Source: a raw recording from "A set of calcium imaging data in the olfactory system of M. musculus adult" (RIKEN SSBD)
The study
The authors use in vivo two-photon GCaMP imaging in adult mice at several levels of the olfactory system, comparing activity during nasal airflow (natural breathing, artificial sniffing or continuous flow) and during odors at several dilutions.

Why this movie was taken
It is one trial of many, in a series that includes odor trials and increased-airflow trials. The stimulus is amyl acetate 1:2000 (inferred from the file label). The tissue is olfactory bulb glomeruli, with GCaMP (variant not recorded) probably in mitral/tufted cell dendrites (inferred). Artificial sniffing, one cycle per 0.6 s, is also inferred. Stimulus times are not recorded; onset at about 43 s is inferred from other trials of the series. Both panels show the same 501 x 24 µm strip. Top: gray fluorescence. Bottom: blurred dF/F against the mean of 36-41 s (black no change, red +30%, yellow +80%, white +150% or more, blue -25%, cyan -50%). Frames are 0.111 s apart, each the mean of 3 scans, from 36.0 to 63.9 s of a 70 s recording. There is no motion or bleaching correction, so tissue movement or bleaching can also change the colours.

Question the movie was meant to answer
Does fluorescence in this strip change during the odor trial, and if so where, when and in which direction?

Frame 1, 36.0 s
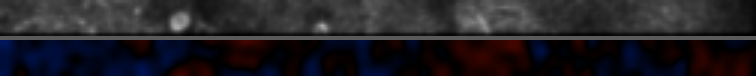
The strip crosses the glomerular layer of the olfactory bulb, where axons of olfactory sensory neurons that share one odorant receptor converge on a glomerulus and release glutamate onto mitral and tufted cell dendrites. Juxtaglomerular interneurons shape that transfer through inhibition, including presynaptic inhibition of the axon terminals. GCaMP, probably in the mitral/tufted dendrites, brightens as calcium enters during synaptic drive and spiking. In other work, airflow alone can also drive this pathway, because many sensory neurons respond to mechanical force, so activity before odor need not be zero. The trial asks which glomeruli amyl acetate excites or suppresses on top of that airflow-driven activity.

At present the tissue is in its pre-odor state, about 7 s before the inferred onset. Diffuse, textured neuropil fills most of the strip, with a brighter, streaky patch that is probably a tuft of dendrites within a glomerulus. Two compact, rounded bright bodies could be juxtaglomerular or tufted cell somata, and their resting brightness alone does not show that they are firing. Calcium signals lie weakly above or below baseline in scattered patches, including a modest rise over the streaky neuropil. These may reflect sniff-linked fluctuation, noise or slight movement; one frame cannot separate them.

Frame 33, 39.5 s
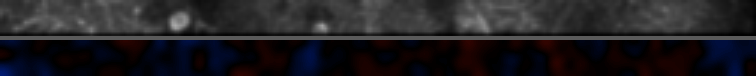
The glomerular network is still in its pre-odor state, and its weak calcium changes follow a rhythm instead of building up. The neuropil on the near side of the larger presumed soma rises and falls by about 6% every 0.60 s, matching the inferred artificial sniff. The streaky tuft swings by about 7% and peaks roughly 0.08 s later. The switching sign of the weak patches is therefore largely sniff-locked; tissue displacement shows almost none of this rhythm. In other work, sensory axons and mitral/tufted cells lock to sniffing without added odor, and tufted and mitral cells differ in timing (PMC7378796). Each airflow cycle probably delivers a small burst of sensory input here too.

The largest of these pulses comes near 38.3 s, when the streaky tuft and the dimmer neuropil beside it brighten together by about 8% on average, 16% at most, then return almost to baseline within 0.2 s. This region spans about 125 µm and has a fairly sharp edge at the tuft. Mouse glomeruli have a median diameter near 78 µm (PMC12686850), so two neighbours sharing airflow drive are likelier than one.

The two presumed somata keep their shape and position without a sustained rise. Any odor response should outlast or exceed these pulses.

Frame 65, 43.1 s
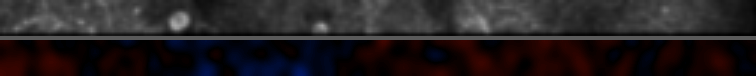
The glomerular network reaches the inferred odor onset with only its airflow-locked activity visible. The neuropil near the larger soma and the streaky tuft keep pulsing about once per 0.6 s, mostly within 5% of baseline. The broad weak rise at 43.1 s over the streaky tuft and much of the neuropil beyond it is one of these pulses, like the one at 40.1 s, so it cannot be attributed to amyl acetate. The larger soma pulses weakly with its neighbouring neuropil, as a cell sharing that input might.

The dim neuropil between the two presumed somata behaves differently: it has almost no sniff rhythm, and from about 41.9 s it drifts to roughly 2–8% below baseline. Its sensory neurons may be barely driven by this airflow. Because the dip begins before the inferred onset, it is probably not odor-evoked suppression; slow drift could produce it, and small losses look proportionally large in dim tissue. The streaky tuft also averages 2–4% low over the same period, so slow changes of this size need no odor. Neither soma shows a sustained rise.

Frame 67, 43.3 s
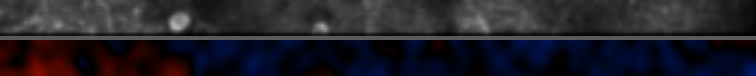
The glomerular neuropil on one side of the larger presumed soma may be starting to respond. Its mean calcium signal moves from about 2% below baseline at 43.2 s to 4% above it at 43.3 s, with the strongest patches reaching 10–16%. That is no larger than an earlier sniff pulse, but it comes when the sniff rhythm should be near its trough, about 3% low. Extra sensory neuron input arriving off the airflow rhythm, exciting mitral/tufted dendrites together, would fit, and the timing matches the inferred odor onset. A single frame could still be a fluctuation or a small focal shift.

Beyond that soma, nearly all the neuropil falls slightly below baseline, including the streaky tuft, at about 3% low. The sniff trough expected there is enough to explain this, so lateral inhibition is not needed. The soma itself shows no clear, uniform rise.

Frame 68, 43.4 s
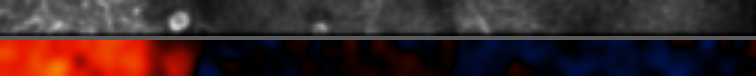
The neuropil on the near side of the larger presumed soma is now strongly activated, which supports the tentative start at 43.3 s. Within about 0.11 s its mean calcium signal climbs from 4% to 35% above baseline, with small patches above 50%, across about 100 µm of tissue that runs out of the end of the strip, so its full width is unknown. These values include detector offset, so the true changes are larger. Areas that were flat or slightly low a frame earlier have joined in. The fine processes brighten in place, so a focal shift is now a poor explanation.

A rise this fast and shared suggests that sensory axons released glutamate nearly synchronously, depolarizing mitral/tufted dendrites and opening calcium channels and NMDA receptors. Amyl acetate is the likely trigger given the inferred onset, although a strong airflow burst remains possible until the response lasts or repeats.

The soma's area rises less, to about 18%, and blur from adjacent neuropil could contribute. Beyond it, tissue including the streaky tuft stays within about 3% of baseline, so the drive is confined to one glomerulus or neighbouring pair, without clear lateral suppression.

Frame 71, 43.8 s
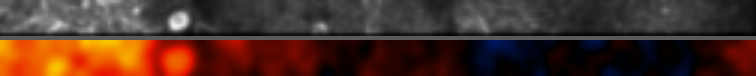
The activated glomerulus reaches a first peak, the larger soma beside it joins in, and a second unit starts to respond. Mean calcium in the glomerulus's neuropil climbs to about 57% above baseline by 43.6 s, with its brightest parts at 70–85%, then eases to about 50% by 43.8 s. A burst of sensory input that is starting to wane would fit, perhaps within one sniff.

The soma jumps from roughly 18% to 38% at 43.5 s, then stays near 42% (about 50% at its centre) as the neuropil eases. A less active band, near 22–25%, separates the two, so blur cannot explain most of the soma's signal. It is probably a tufted or periglomerular cell with dendrites in this glomerulus, and somatic spiking could admit the calcium; slower somatic clearance may help it hold. In other work, most odor-responsive juxtaglomerular cells lie within 20 µm of the glomerulus they follow (PMC3578271), as this one does.

The dim neuropil between the somata rises steadily from zero at 43.4 s to about 13%, more than three times its largest pre-odor value, so a weaker or slower drive is probably reaching a neighbouring glomerulus. Some out-of-focus light remains possible. The far end rises by a similar amount. The streaky tuft stays about 2% below baseline.

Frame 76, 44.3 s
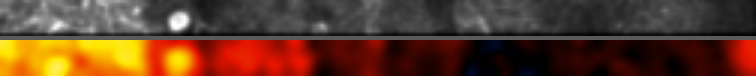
The principal glomerulus receives a second burst of excitation, which probably builds on calcium left from the first. Its mitral/tufted dendrites ease to about 42% above baseline at 43.9 s, then climb to about 80%, with the brightest parts near 100%, by 44.2 s before slipping to 69%. The peaks are about 0.55–0.6 s apart, matching the sniff rhythm already present before odor, so sensory axons are probably delivering odor input sniff by sniff. The repeat makes one chance airflow burst unlikely.

The larger soma follows, rising from about 40% to 71% and then holding as the neuropil slips, consistent with somewhat slower somatic clearance.

The second, weaker unit is clearly recruited. The dim neuropil between the somata climbs to about 28% across 70 µm, ending sharply near the smaller soma. It keeps rising while the principal glomerulus fades between its two bursts, and shows no matching pulse, so out-of-focus light fits poorly; a separate, less strongly or more slowly driven glomerulus is likelier. The neuropil between the smaller soma and the streaky tuft gains up to 9%, above its pre-odor range. The far end also reaches about 27%. The streaky tuft goes from about 7% low at 44.0 s to baseline, a swing its sniff rhythm can explain, without clear suppression.

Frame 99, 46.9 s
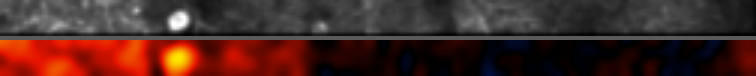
The principal glomerulus now pulses with every sniff while its response passes its maximum and weakens. Calcium in its mitral/tufted dendrites peaks at about 78%, 75%, 63% and 58% above baseline near 44.7, 45.3, 45.9 and 46.5 s, falling between these to 55%, 49%, 41% and 35%. The 29% at 46.9 s is the next trough. Crests and troughs decline together, so repeated bursts of sensory axon input are probably shrinking, not stopping. Adaptation of sensory neurons or presynaptic inhibition of their axons could do this; in other work, glutamate release onto these dendrites itself often adapts over successive odor inhalations (PMC8059884).

The larger soma pulses with the neuropil but weakens far less, still cresting near 82% at 46.5 s and dipping only to 67% at 46.9 s. Slower clearance or continued spiking would produce that. The weaker unit between the somata reaches about 31% at 45.0 s, then settles around 15–18% without a clear sniff rhythm, and the far end also declines.

The streaky tuft stays between about 6% low and 2% high, averaging 3% low, within its pre-odor variability, so no suppression is evident there yet.

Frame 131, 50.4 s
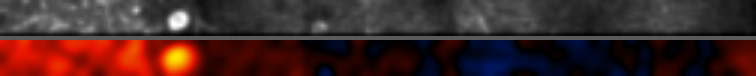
The principal glomerulus settles into a sustained, weaker response that still pulses with each sniff. Its mitral/tufted dendrites crest at about 52% above baseline near 47.1 s and 44% at 50.2 s, with troughs of 24–29% between, so the low point at 46.9 s was a sniff trough. Averaged over the sniff cycle, calcium eases only from about 42% to 35%. Sensory axons therefore probably still deliver a burst each cycle. Adaptation or presynaptic inhibition could set the lower level; odor has probably not ended, because the pulses remain several times larger than before onset.

The larger soma alternates between about 60% and 80% in step, averaging near 69%. It falls and refills each sniff, so slow clearance alone cannot hold it up and continued spiking is likelier. The weaker unit between the somata fades gradually from about 15% to 8%, as a glomerulus with weaker drive might.

The streaky tuft sinks from about 1% low to 5–9% low on average, reaching 11–12% low at 49.4–49.9 s, beyond any pre-odor value. The neuropil beyond it dips less. The tissue between the tuft and the smaller soma stays at or above baseline, so uniform bleaching does not explain this. Lateral inhibition, or weaker sensory drive to the tuft's glomerulus, could.

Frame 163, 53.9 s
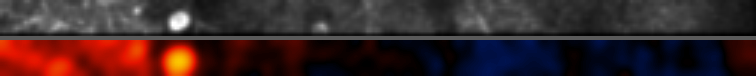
The principal glomerulus keeps a sustained, sniff-locked response about 10 s after the inferred onset, with only a shallow decline. Its mitral/tufted dendrites crest at about 46% above baseline at 50.7 s and 40% at 53.7 s, with troughs near 18–23% between, including 51.6 s. The cycle average slips from about 35% to 29%. Each recovery shows that drive continues, probably sensory input relayed and amplified within the glomerulus. Pulses of about 20% against 6% before onset suggest that odor is still present.

The larger soma rises and falls alongside, between about 54% and 74%, averaging near 65%. This supports shared glomerular input with ongoing spiking. The soma has lost only about a seventh of its peak, whereas the neuropil has lost more than half, so the two adapt differently. The weaker unit between the somata hovers at 3–11% and still shows little rhythm.

The streaky tuft averages about 7% low and swings between 2% and 12% low; the neuropil beyond is about 3–4% low. The tuft still pulses, by about 4% instead of 7%. A lower mean with smaller pulses makes a weak loss of airflow-driven activity more plausible than bleaching, though slow focal drift is not excluded.

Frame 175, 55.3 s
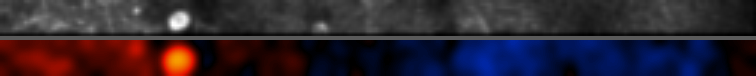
The principal glomerulus still pulses with the sniff cycle while its response slowly weakens. Its mitral/tufted dendrites crest at about 36% above baseline at 54.3 s and 35% at 54.9 s, with troughs of 18% at 54.0 s and 16% at 54.7 s, then fall to 13% at 55.3 s, slightly the lowest since the response began. This continues the 0.60 s rhythm that has run since onset, as repeated sensory axon bursts with clearance between them would produce. The last value comes when a trough is due, so it does not yet show that odor has ended.

The larger soma follows, alternating between roughly 70% and 54% and ending near 51%. Falls this quick within each cycle show that its high plateau needs continued spiking. In-plane tissue movement is too small to produce these swings.

The weaker unit has faded to within a few percent of baseline, ranging from 0 to 8%. The streaky tuft sinks to roughly 9–12% low and the neuropil beyond to 5–8%, even while the glomerulus peaks. Weak suppression fits this best; slow focal drift remains possible.

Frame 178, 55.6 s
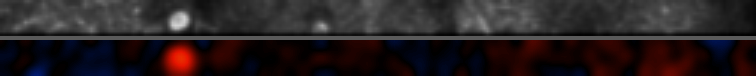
The principal glomerulus loses its excitation while the streaky tuft and neuropil beyond are released from their dip. Calcium in the glomerulus's mitral/tufted dendrites falls from about 13% above baseline at 55.3 s through 8% and 3% to about 1% below it at 55.6 s, although the next sniff-timed crest was due near 55.5 s. Missing a beat after some 20 regular ones is strong evidence that sensory axons have lost the odor drive. Odor offset is the likely cause: in the paired airflow trial of this strip, the responses also collapse at about 55–56 s. The larger soma falls from about 51% to 28%, as reduced spiking and remaining calcium would produce.

The tuft stays about 11% low until 55.4 s, then passes 4% low to reach 3% above baseline by 55.6 s, and the neuropil beyond goes from 7% low to 4% high. This is too fast for bleaching or slow drift. A sniff pulse is due there, but pulses in the tuft during odor spanned only about 4%, so relief from suppression is likely. The tissue shifts by less than 1 µm, too little in the plane to matter; a shift in depth is not excluded. The weaker unit barely changes.

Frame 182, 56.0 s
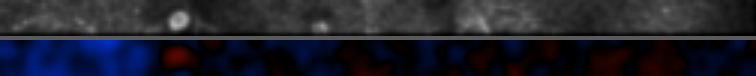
The principal glomerulus has lost its odor-driven excitation and now sinks below its pre-odor level. Mean calcium in its mitral/tufted dendrites falls from about baseline to 9% below it by 56.0 s, up to 16% in places, with no rebound for about 1 s since the crest near 55.0 s. That is longer than one sniff cycle, so a deep trough is ruled out and odor offset is the likely cause. Airflow supported part of the baseline, as the pre-odor sniff pulses showed, so adapted sensory axons, lingering inhibition or after-hyperpolarization could produce the undershoot. Bleaching cannot explain the speed.

The larger soma drops from about 28% to 7%, as expected if spiking stops and calcium clears.

The streaky tuft and neuropil beyond crest at about 8% at 55.7 s, then return to baseline by 55.9 s. The brief crest is probably a sniff pulse, but its following trough sits about 10% above the troughs late in the odor response, so the underlying level has risen. Relief from suppression fits that upward step. The weaker unit slips about 2% below baseline.

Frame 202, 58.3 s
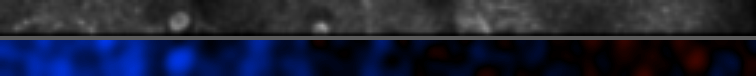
The principal glomerulus stays suppressed after losing its odor drive, and the larger soma follows it below baseline. The glomerulus's mitral/tufted dendrites sink to roughly 13% low and remain there for about 2 s, so a brief after-hyperpolarization alone is unlikely. Their sniff pulses have also shrunk, from about 6% before odor to under 2%, which suggests that airflow no longer drives them as it did. Adapted sensory neurons, inhibition of their axons or lasting changes in the dendrites could cause this. The soma falls gradually, from about 7% above baseline to 19% below by 58.3 s, as if it is losing the same input. The weaker unit's neuropil drifts to about 8% low.

The streaky tuft and neuropil beyond do the opposite: they keep pulsing every 0.6 s by 5–7%, with crests of 7–10%, around an average raised by about 4–5% until 57.6 s. So airflow itself continues, and only the glomerulus that was excited has gone quiet. Their average then returns near baseline by 58.3 s. Small displacements, just under 1 µm, accompany the crests at 56.4 and 57.5 s, but in the plane they are too small to produce them. In other work, mitral/tufted glomeruli excited by an odor often fall below baseline afterward, while those suppressed by it rebound (PMC13066794).

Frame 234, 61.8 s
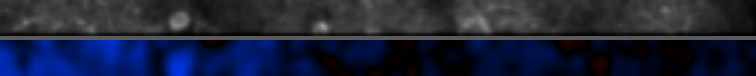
The principal glomerulus and the larger soma remain in their lowered state, with no clear recovery nearly 6 s after the undershoot set in. The glomerulus's mitral/tufted dendrites stay about 12% below baseline, still almost without sniff pulses. The soma ranges from about 9% to 20% low, and the weaker unit's neuropil stays 5–9% low. Lasting adaptation of the sensory neurons, reduced transmitter release or a change in the dendrites could be lowering airflow-driven activity here. Bleaching fits poorly: neighbouring tissue has lost only about 2%, and bleaching would dim the pulses only slightly, not erase them. In the paired airflow trial of this strip, the late loss is instead deepest in the streaky tuft, about 20%, which airflow excited most strongly. The loss therefore follows whichever tissue was driven, although faster bleaching of bright cells could add to it.

The tuft and neuropil beyond keep pulsing with the sniff by about 5–7%, with crests near 5–6% at 59.9–60.4 s and a lower average, about 1–3% low, by 61.8 s. This is within pre-odor variability, so their earlier rebound has ended, and no odor-like excitation returns anywhere in the strip.

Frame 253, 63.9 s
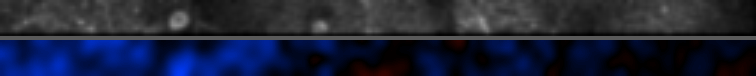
The responding glomerulus and its neighbouring soma stay in their lowered state to the end of the movie, about 8 s after the undershoot began, and no tissue regains odor-like excitation. The glomerulus's mitral/tufted dendrites remain about 12% below baseline and the larger soma about 15%, ranging from 12% to 19%. The weaker unit stays around 5–9% low, while the streaky tuft still pulses with the sniff around an average of about 5% low and the far end is within a few percent of baseline. Reduced airflow drive, perhaps from adapted sensory neurons, could persist this long, and the near loss of sniff pulses in the principal glomerulus favours it over bleaching. The tuft's slow slide may include some general drift or bleaching. The soma's loss is strongest toward one side, so slight displacement probably contributes there; its dim centre, probably a nucleus that excludes GCaMP, still lies in the plane, which argues against a large focal change.

Overall, one glomerulus (or a neighbouring pair) and its adjacent soma show a clear excitation from about 43.3 to 55.5 s, pulsing with each sniff, with a weaker unit joining. The streaky tuft is weakly lowered during that time and rebounds at its end; why remains uncertain.

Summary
In a glomerulus, sensory axons sharing one odorant receptor excite mitral/tufted dendrites, and local inhibition shapes that drive. Before about 43 s, calcium in the strip pulsed by 6–7% every 0.60 s, so airflow alone was probably driving it sniff by sniff. At 43.3–43.4 s, one glomerulus or neighbouring pair, about 100 µm of it visible, rose together to a mean of 35% above baseline, ending just short of a large soma. Its sniff-locked crests reached about 80% near 44.2–44.7 s, then declined to 44% by 50.2 s and 35% by 54.9 s, with troughs roughly 20% lower throughout, as adaptation or presynaptic inhibition could produce. The adjacent soma, probably a tufted or periglomerular cell, joined at 43.4–43.5 s, crested near 84% and still averaged about 63% at 54–55 s. A weaker unit reached about 31% at 45.0 s without clear sniff pulses, then faded. Excitation collapsed at 55.3–55.6 s, when the next sniff crest failed to appear, probably at odor offset. By 56.0 s the glomerulus was 9% below baseline and then settled near 12–13% low; the soma followed, to 15–20% low. Both stayed low to the end. All sizes include detector offset, so true changes are larger.

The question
Yes, fluorescence changes, and the movie answers this clearly for excitation and for the late decrease, less so for decreases during odor. The principal glomerulus rises from 43.3 s, unmistakably at 43.4 s, with the adjacent soma from 43.4–43.5 s and the weaker unit from about 43.5 s. The principal glomerulus and soma remain raised until about 55.3 s; by 55.6 s the neuropil is at baseline while the soma is still about 28% up. The streaky tuft is never excited by the odor. It sinks to about 7–10% low on average from about 48 s, somewhat beyond its pre-odor range, and rebounds above baseline at 55.6 s. The late decrease is deepest where excitation was strongest. In the paired airflow trial of the same strip, that tuft is instead the most strongly excited tissue, so its silence here reflects the stimulus and not unhealthy or unlabelled tissue. Inferred stimulus timing and a single odor trial leave amyl acetate likely, not proven, as the cause.

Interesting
1. The soma outlasts its neighbouring neuropil: near 50 s it averages about 66% while the neuropil, once almost level with it, has fallen to 35%. Both still pulse with each sniff, so continued spiking is likelier than slow calcium clearance alone. The difference is clear; the mechanism is a guess. Simultaneous cell-attached recording and axon-terminal imaging would test it.

2. The responding glomerulus falls below its pre-odor level within about 0.5 s of losing excitation, and its sniff pulses shrink from 6% to under 2%, while the streaky tuft keeps its own. Airflow therefore continues but no longer drives this glomerulus normally. Adapted sensory neurons, whose peripheral adaptation has been found to explain habituated glomerular responses in other work (PMC4585128), or lasting inhibition could do this. I am fairly sure the fall is mostly biological, because bleaching would not erase the pulses. Longer recordings with a calcium-insensitive reference, axon-terminal imaging and GABA-B block would separate the causes.

3. The streaky tuft is low during the response and steps up by about 14% as the principal glomerulus collapses. Lateral inhibition and its release could link them, but in other work suppressed mitral/tufted calcium was nearly always accompanied by reduced glutamate input (PMC8059884), so weaker sensory drive is as plausible. I am moderately confident in the step and unsure of the cause. Motion-corrected repeats with glutamate imaging and interneuron silencing would test it.

